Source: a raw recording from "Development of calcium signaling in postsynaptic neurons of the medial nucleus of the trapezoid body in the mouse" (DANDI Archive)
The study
The authors image calcium in neurons of the medial nucleus of the trapezoid body (MNTB), an auditory brainstem relay driven by the calyx of Held, in slices from mice aged one day to three weeks (hearing onset is at about day 12). They give transmitter receptor agonists or trains of electrical stimuli.

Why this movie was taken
It is one of many recordings made to compare calcium signalling through different receptors across ages. Here NMDA, agonist of NMDA-type glutamate receptors, is applied to a slice from a male mouse at postnatal day 14. Dose and application times are not stored. Left: widefield GCaMP fluorescence (brighter when calcium rises), fixed contrast, not bleach-corrected. Right: dF/F against each pixel's first 40 s, smoothed and roughly bleach-corrected, from -5.9% (black) to +17.8% (white); dark grey is no change. Motion is not corrected: in the right panel, paired light and dark edges suggest tissue movement, slowly darkening cells may be bleaching, and horizontal bands or uniform shifts may be optical. 100 frames, one in two raw frames, about 6 s apart, 0 to 594.8 s; pixels binned 4x4. Scale not recorded; the picture may be rotated or mirrored. The recording was not chosen for its content and may be uneventful.

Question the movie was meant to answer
Does calcium in MNTB neurons at this age change during a recording with NMDA application, and if so when, in which cells and how?

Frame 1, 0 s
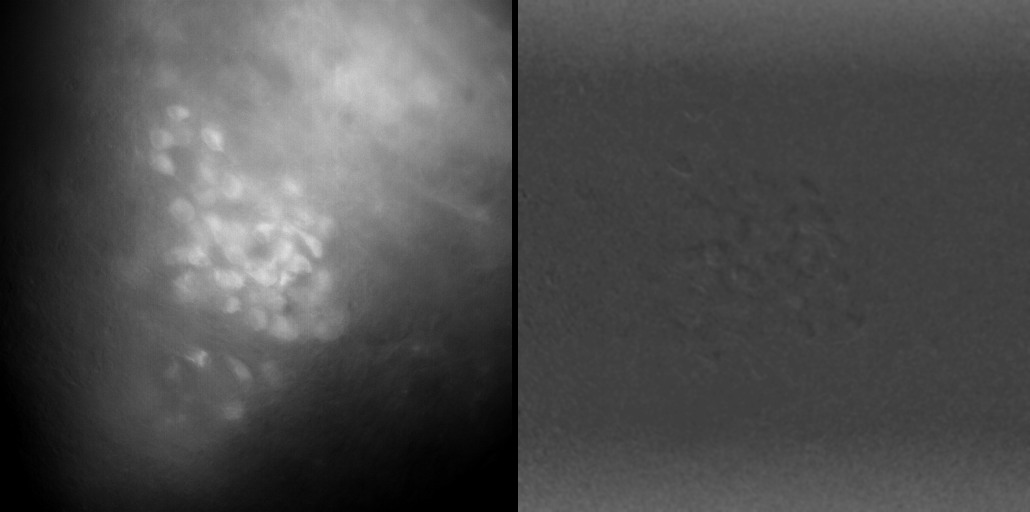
The cluster of bright, rounded cell bodies is most likely a group of MNTB principal neurons expressing GCaMP, packed together with a few scattered cells on either side; the haze around them probably comes from out-of-focus cells and neuropil. Each principal neuron normally receives one giant terminal, the calyx of Held, whose glutamate opens fast AMPA receptors and drives precisely timed spikes; the neuron then inhibits targets in the superior olive. NMDA receptors add a slower current and admit calcium directly, but magnesium blocks their pore near resting voltage, so bath NMDA must work largely by depolarising the cell, which also recruits voltage-gated calcium channels. Other work disagrees on how much NMDA current survives hearing onset: one study reports a decrease in receptor expression at this type of synapse, another reports currents that persist but become faster in mouse and rat, with GluN2A/2C-containing receptors after onset (both cited in PMC5541344). GluN2C weakens the magnesium block (PMC6527682), so some entry near rest is possible. At P14, about two days after onset, the experiment therefore asks how much NMDA-driven calcium entry remains.

For now the neurons appear to be at baseline: dF/F is nearly uniform over the cluster, with no soma standing out as a filled bright spot. The faint paired edges around somata fit slight tissue movement rather than calcium. Differences in raw brightness between neurons cannot be read as differences in resting calcium, because GCaMP expression and depth also set them.

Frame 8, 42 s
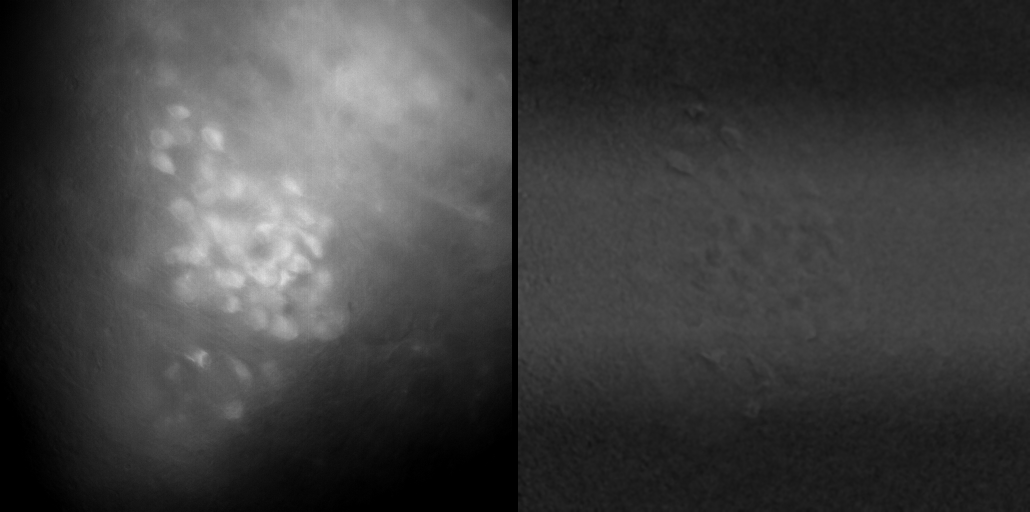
The MNTB neurons stay at calcium baseline through these 42 s: no soma fills in with a rise in dF/F, and the cells keep their raw brightness. That quiet is plausible for a slice, where the cochlea is gone and many calyx axons are probably cut from their parent neurons. In other work, low-threshold potassium channels also hold mature principal neurons near rest, where magnesium keeps NMDA receptors blocked. Brief transients could still fall between frames 6 s apart.

Nothing here yet shows that NMDA has reached the cells, or that they fail to respond to it. The dark bands that appear at about 30 s cross cells and cell-free tissue alike, so they are optical and not a fall in calcium. The faint edges on the scattered cells, and the slightly darkened spots in the cluster by 42 s, fit a small tissue shift, perhaps with some bleaching.

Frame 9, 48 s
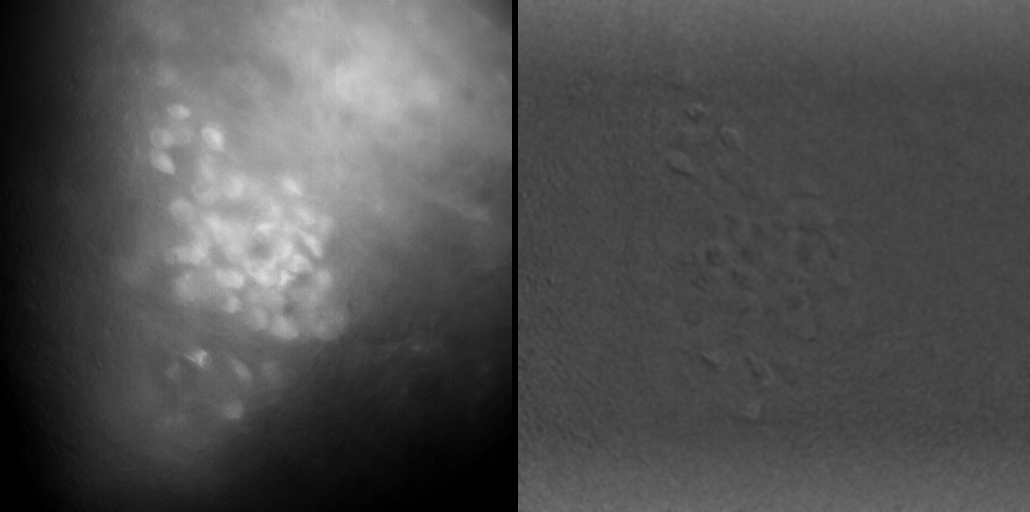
The MNTB neurons are still at calcium baseline at 48 s, with no soma filling in and none gaining raw brightness. The banding has reversed within one 6 s step, its dark edges turning lighter than the middle across cells and empty tissue alike, which supports the earlier reading that it is optical and not a calcium signal.

A few somata in the cluster stay slightly darker than their surroundings. GCaMP bleaching in the brightest cells, or a small drift in focus, probably explains this better than a true fall in calcium, because resting calcium is already low and leaves little room to drop. The persistent edges on the scattered cells still fit a small tissue shift. If NMDA has arrived, it has not yet depolarised these neurons enough to produce a detectable calcium rise; without the application time, that cannot be called a failure to respond.

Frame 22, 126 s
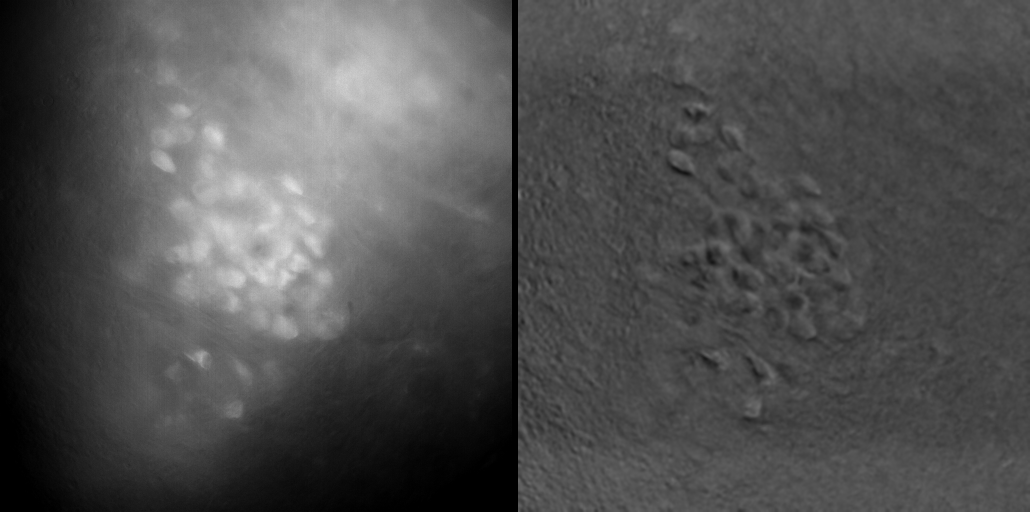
The MNTB neurons still show no clear calcium response by 126 s. Instead, the slice is slowly shifting or swelling: light and dark edges around the somata deepen steadily from about 72 s, and similar relief appears in the tissue beside the cluster, where there are no distinct labelled cells. A gradual change shared by cells and surrounding tissue points to drift, probably with a little focus change. NMDA-driven entry should instead fill whole somata with signal.

A few neurons do look faintly lighter across much of the soma, notably one in each scattered group and one at the cluster's edge, while several cluster neurons darken. The light cells were already hinted at by 48 s and grow in step with the edges, so coming into better focus explains them more simply than calcium entry, though a small, slow rise cannot be excluded. The darkening likewise fits focus loss or bleaching. Nothing yet indicates that NMDA has relieved the magnesium block in these cells.

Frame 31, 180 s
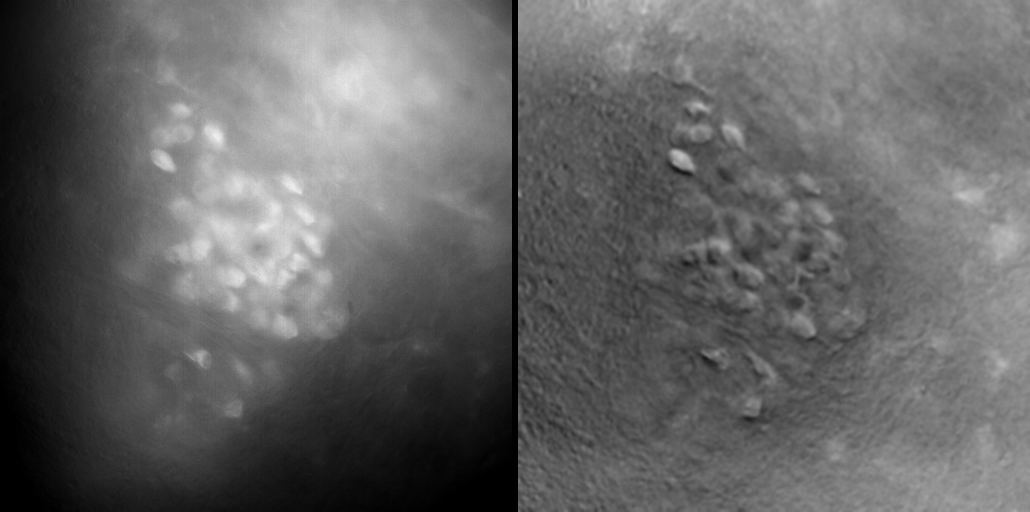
Calcium now rises abruptly, probably because NMDA has reached the slice and begun depolarising its cells. Little changes through 162 s except continuing drift. The tissue beside the cluster lightens faintly by 168 s, and by 180 s it brightens broadly, with several blurred, soma-sized spots. The uneven pattern and cell-like spots argue against an optical shift; the spots are probably out-of-focus neurons and the haze active neuropil, of unknown identity.

The MNTB neurons join in unequally. In one scattered group, several somata fill with signal, one strongly, and some cluster neurons turn from dark to light across the soma, while others stay dark. This speed and filling fit calcium entry through NMDA receptors, plus voltage-gated channels once depolarisation relieves the magnesium block. The stronger rise outside the cluster could reflect earlier drug arrival, or weaker NMDA currents and potassium-channel clamping in principal neurons. Glutamate released by excited neighbours might also contribute.

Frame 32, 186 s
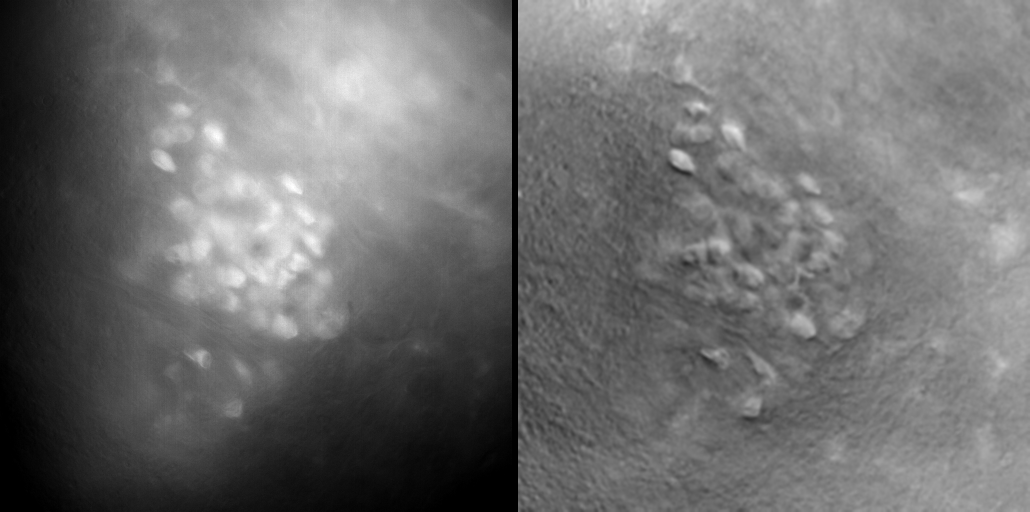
The calcium rise is now spreading through the MNTB neurons themselves. In the scattered group beside the cluster, a second spindle-shaped soma brightens strongly next to the one that led at 180 s. Within the cluster, several somata along one flank lighten further, and blurred, probably deeper cells fill in at its edges, including one at the far corner. Whole somata gain signal without a matching deepening of their dark edges, so calcium entry explains this better than drift.

The cell-like spots outside the cluster gain only about 1% over the same 6 s and do not stand out further from their surroundings. Their earlier rise followed by MNTB recruitment favours a delay in the principal neurons, from later drug arrival or slower depolarisation against their potassium channels, over simple unresponsiveness. Recruitment is still uneven in time: somata farthest from the early-responding tissue have gained least. A soma near the cluster's edge still looks dark but has also gained about 4% since 162 s; drift had darkened it beforehand, so it is responding and not silent. Differences in depth, NMDA receptor number or indicator level could also shape the size of each rise.

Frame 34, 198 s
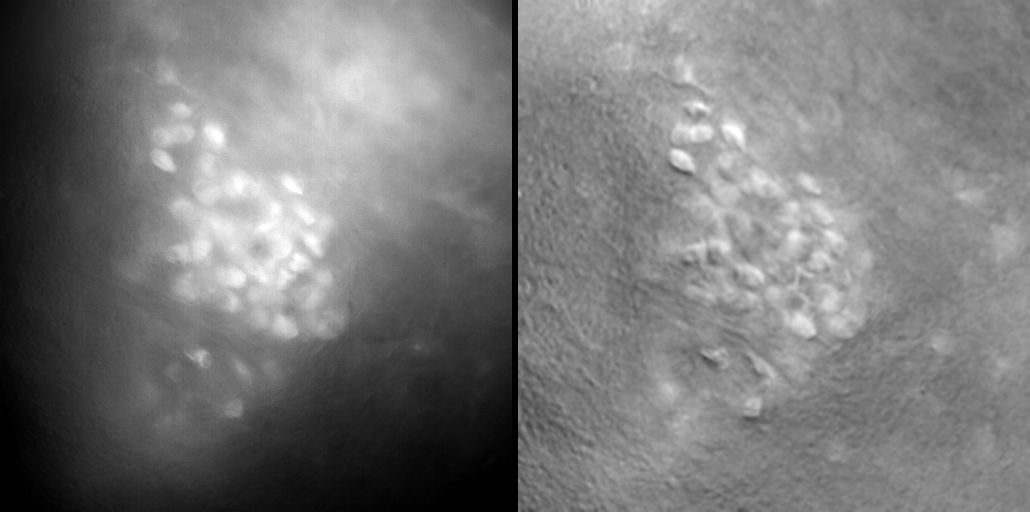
The calcium rise now takes in most of the MNTB cluster. By 192 s, somata along the flank facing the early-responding tissue and at the far corner are filling, and by 198 s the signal reaches much of the cluster, including the haze between cells, probably deeper neurons and dendrites. In the scattered group, two adjoining rounded somata fill in beside the spindle-shaped cells. Drift edges change little, so calcium entry remains the better explanation. A few somata still show dark centres or sides left by the earlier drift, but these places gain signal too.

Beyond the cluster, on the side away from the first responders, blurred soma-sized spots appear at 192 s and strengthen, while the early tissue and its spots fade from their maximum at about 186 s. This order by position suggests a front crossing the slice, favouring arriving NMDA, or activity spreading between cells, over potassium-channel delay alone. A background shift would not lower one side while the other rises, so the fading probably reflects a real fall behind the front, as calcium is cleared or drive weakens.

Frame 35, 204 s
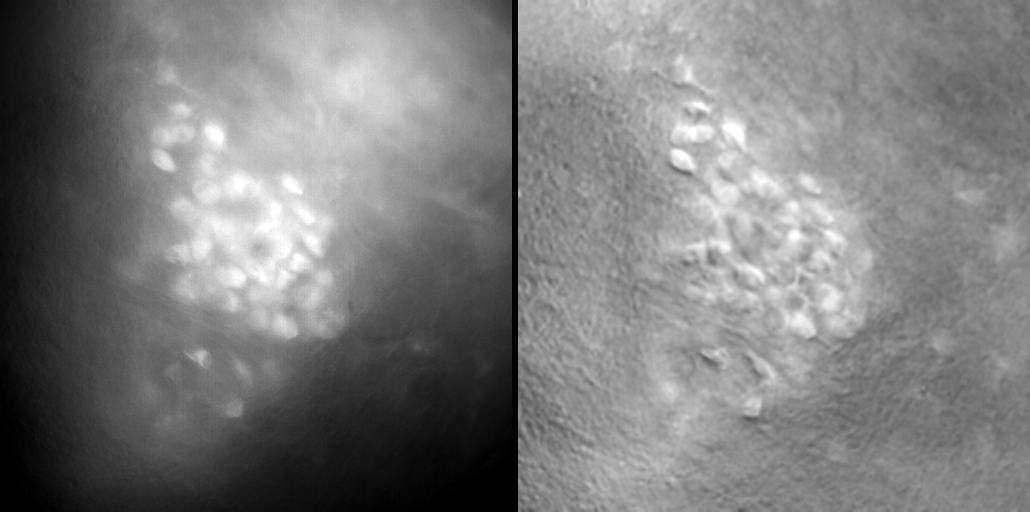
Calcium is still climbing in the MNTB neurons at 204 s. The tracked cluster somata gain on average another 1.5% over this step, somewhat less than the 2% per step before it, so entry through NMDA receptors and voltage-gated channels still outruns pumps, exchangers and mitochondrial uptake, but by a narrowing margin. The scattered group and the flank that filled first are gaining least, and the somata on the flank facing away from the first responders are gaining most.

Beyond that flank, the tissue also lightens, across areas without distinct cells as well as around the blurred soma-sized spots, while the tissue that responded first keeps fading. Opposite changes on the two sides of the cluster are hard to explain as an optical shift. The response front is more likely still advancing across the slice, as expected if NMDA reaches successive regions or activity passes between cells. Neuropil and out-of-focus neurons probably carry the smooth part. Mitochondrial flavoproteins may add to it, since in other work calcium entry raises their green autofluorescence (PMC4525056). Dark centres left by drift still hide the full size of the rise in some somata.

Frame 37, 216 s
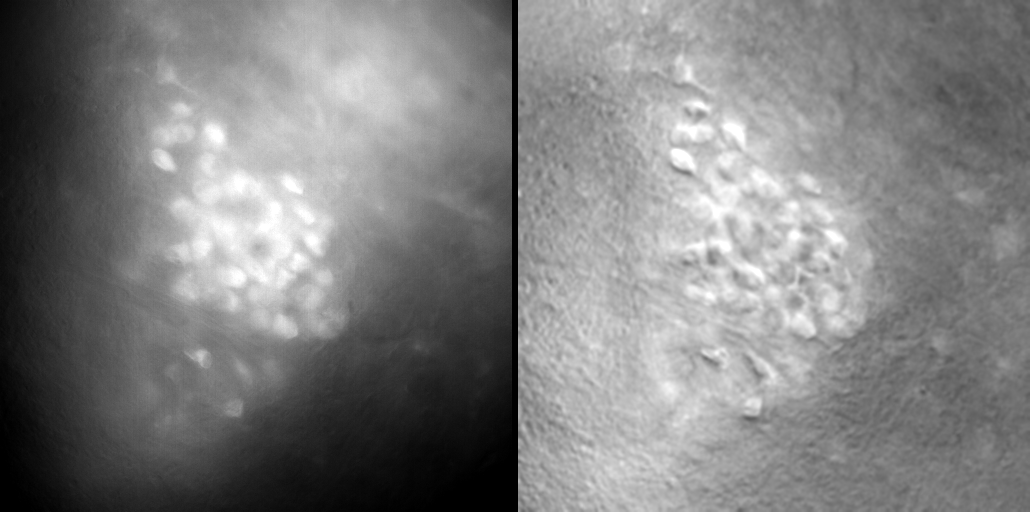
The MNTB neurons reach their calcium peak at about 210 to 216 s, some 40 s after the first tissue responded. The cluster somata average about 12% above their level just before the response. All those that could be tracked rise, by roughly 8 to 16%, although out-of-focus signal contributes to each. The flank facing the first responders peaks first and already dims slightly by 216 s, while the opposite flank still gains. Entry through NMDA receptors and voltage-gated channels is therefore probably just balanced by extrusion and uptake on average, with each region passing its own peak in turn. A rise spread over tens of seconds fits bath NMDA better than a brief synaptic burst.

On the far side, tissue without distinct cells keeps lightening to about 9%, and the tissue that responded first continues to fade. The horizontal bands at 210 s are optical, but this lightening also appears in the part of the field they spare and persists after they pass. It is therefore better read as the same front still moving away from the first responders, carried by neuropil and out-of-focus cells, possibly with some metabolic autofluorescence.

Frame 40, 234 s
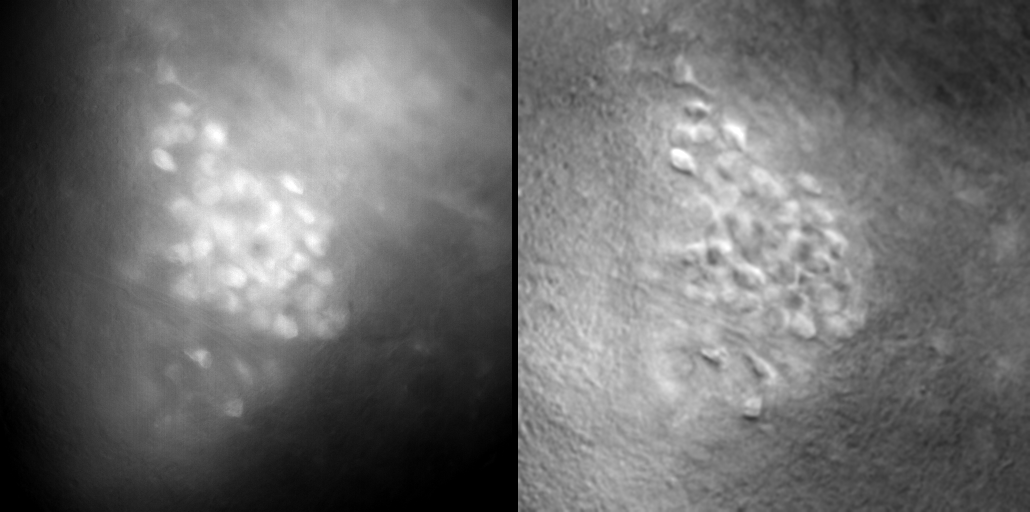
Calcium in the MNTB cluster is now falling from its peak. From 222 s the cluster somata lose signal steadily, and by 234 s they average about 10% above their pre-response level against 12% at the peak, with dark centres and sides showing through again. The fall is furthest along on the flank facing the first responders, which peaked earliest, while the opposite flank and the scattered neurons stay brightly filled. Recovery in the cluster therefore roughly follows the order of recruitment, with the scattered neurons as an exception, perhaps because their calcium load or clearance differs.

Part of the dimming is shared: tissue without distinct cells also fades, as expected if the haze carries the same response, and a broad area beyond the early-responding flank darkens abruptly at 234 s, which is more likely optical. The cluster somata also stand out less from the tissue beside them, which favours a real fall. Pumps, exchangers and mitochondria would then be removing calcium faster than it enters, perhaps because NMDA is washing out or its receptors are desensitising or inactivating with calcium. Every tracked soma remains above its starting level, so calcium has not returned to baseline.

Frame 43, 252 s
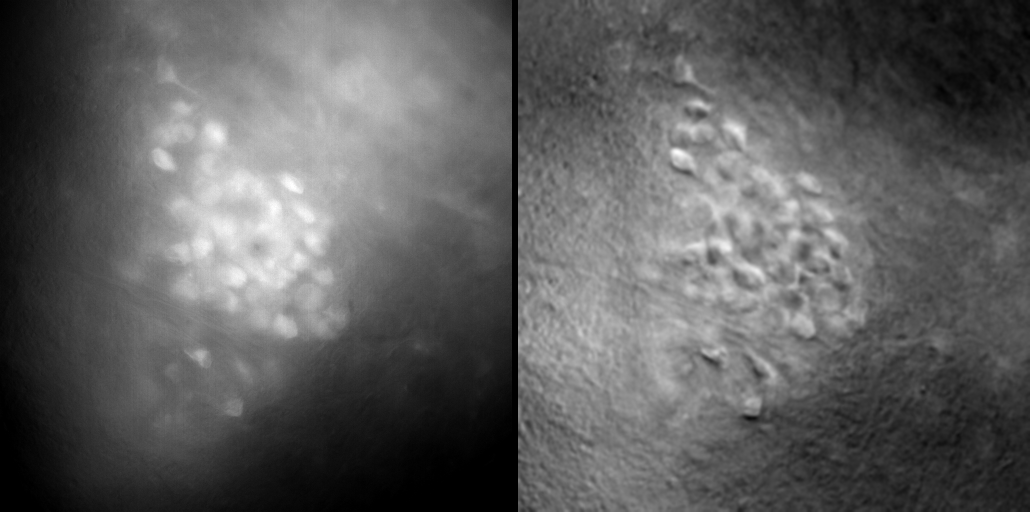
The MNTB neurons keep losing calcium signal at about the same rate, and all the tracked cluster somata are still above their starting level at 252 s, over a minute after the response began. On average they keep roughly 60% of the peak. The scattered leaders and the soma at the cluster's far corner remain filled though dimmer, and the cluster's haze and the blurred, probably deeper cells on its later-responding side fade as well. Much of this fading is shared with tissue around the cells, so out-of-focus signal blurs the true rate of recovery in each neuron.

The tissue beyond the early-responding flank lightens at 240 s and darkens sharply by 252 s, as does cell-free tissue toward the opposite margin. That reversal supports an optical origin and should not be read as calcium clearance.

A signal this prolonged fits residual NMDA still driving some entry, or slow release of calcium taken up by mitochondria. Slow GCaMP unbinding alone would be unlikely to sustain it this long. Dark soma edges persist, so drift still prevents a cell-by-cell measure of recovery.

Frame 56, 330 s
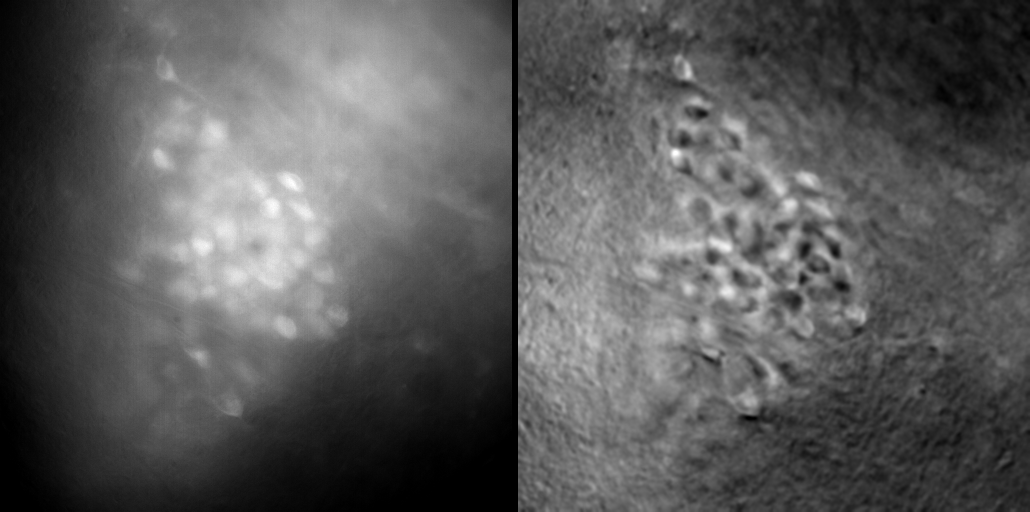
The MNTB neurons recover more slowly now. The quick fall ends at about 258 s; from 252 to 330 s the cluster somata lose signal gradually, from about 8% to 5% above their pre-response level, so more than a third of the peak remains. Extrusion and uptake still outpace entry, perhaps as NMDA washes out or its receptors desensitise, while residual drive or calcium released from mitochondria could sustain what is left. Tissue beyond the later-responding flank stays raised by nearly 7%, so the response has not cleared evenly.

Focus is changing faster over this stretch and takes part in the loss. Several scattered cells filled at 252 s are reduced to bright rims or one-sided edges, some outlying cells and a corner soma gain crisp outlines, and others blur. Many cluster somata now look dark beside the bright haze, but few have fallen below their starting level. Bleaching alone should dim the haze as well, so the shift in focus explains their loss of contrast better. NMDA-driven ion and water entry could also swell neurons, but that is a guess. Brightening at a few rims and processes fits refocusing, so I see no second wave of calcium entry.

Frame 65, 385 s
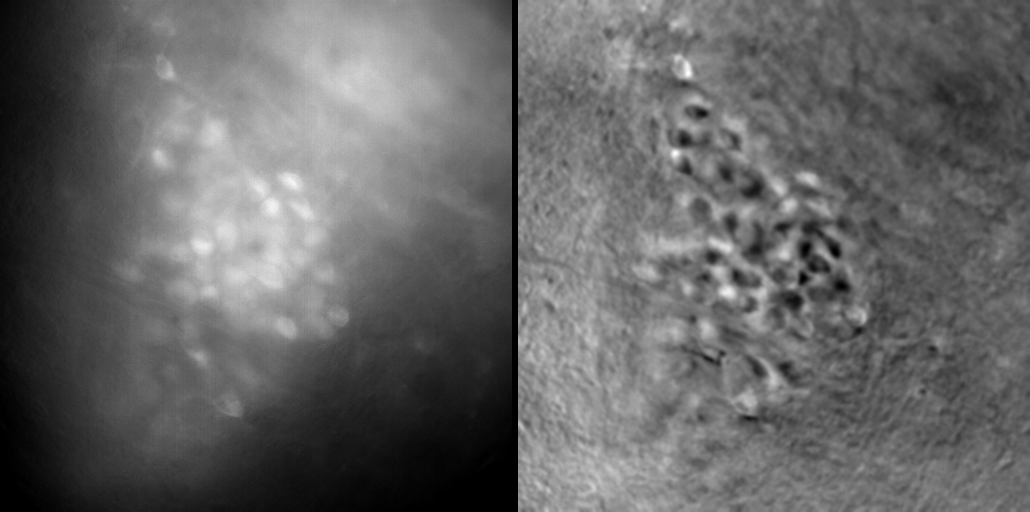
The MNTB neurons continue their slow recovery between 330 and 385 s. No soma refills, and the cluster somata fall on average from about 5% to 3% above their pre-response level, a pace little changed from the preceding minute. This tail could be the last slow clearance of calcium, including release from mitochondria, or weak entry from residual NMDA. The continuing change of focus also removes light from somata that were sharp at the start, so the tail cannot be read as calcium alone; only a few somata have yet dropped below their starting level.

The tissue around the cells lightens from about 366 s, most abruptly at 373 s, including areas without distinct cells toward the margins, so this is optical and not new neuropil activity. The bright and dark edges on the scattered neurons change less than in the previous interval, suggesting that tissue drift has slowed but not stopped.

The absence of a second, sustained rise argues against calcium overload in these neurons. Extrusion probably keeps pace with any residual NMDA-driven entry, although drug washout cannot be confirmed.

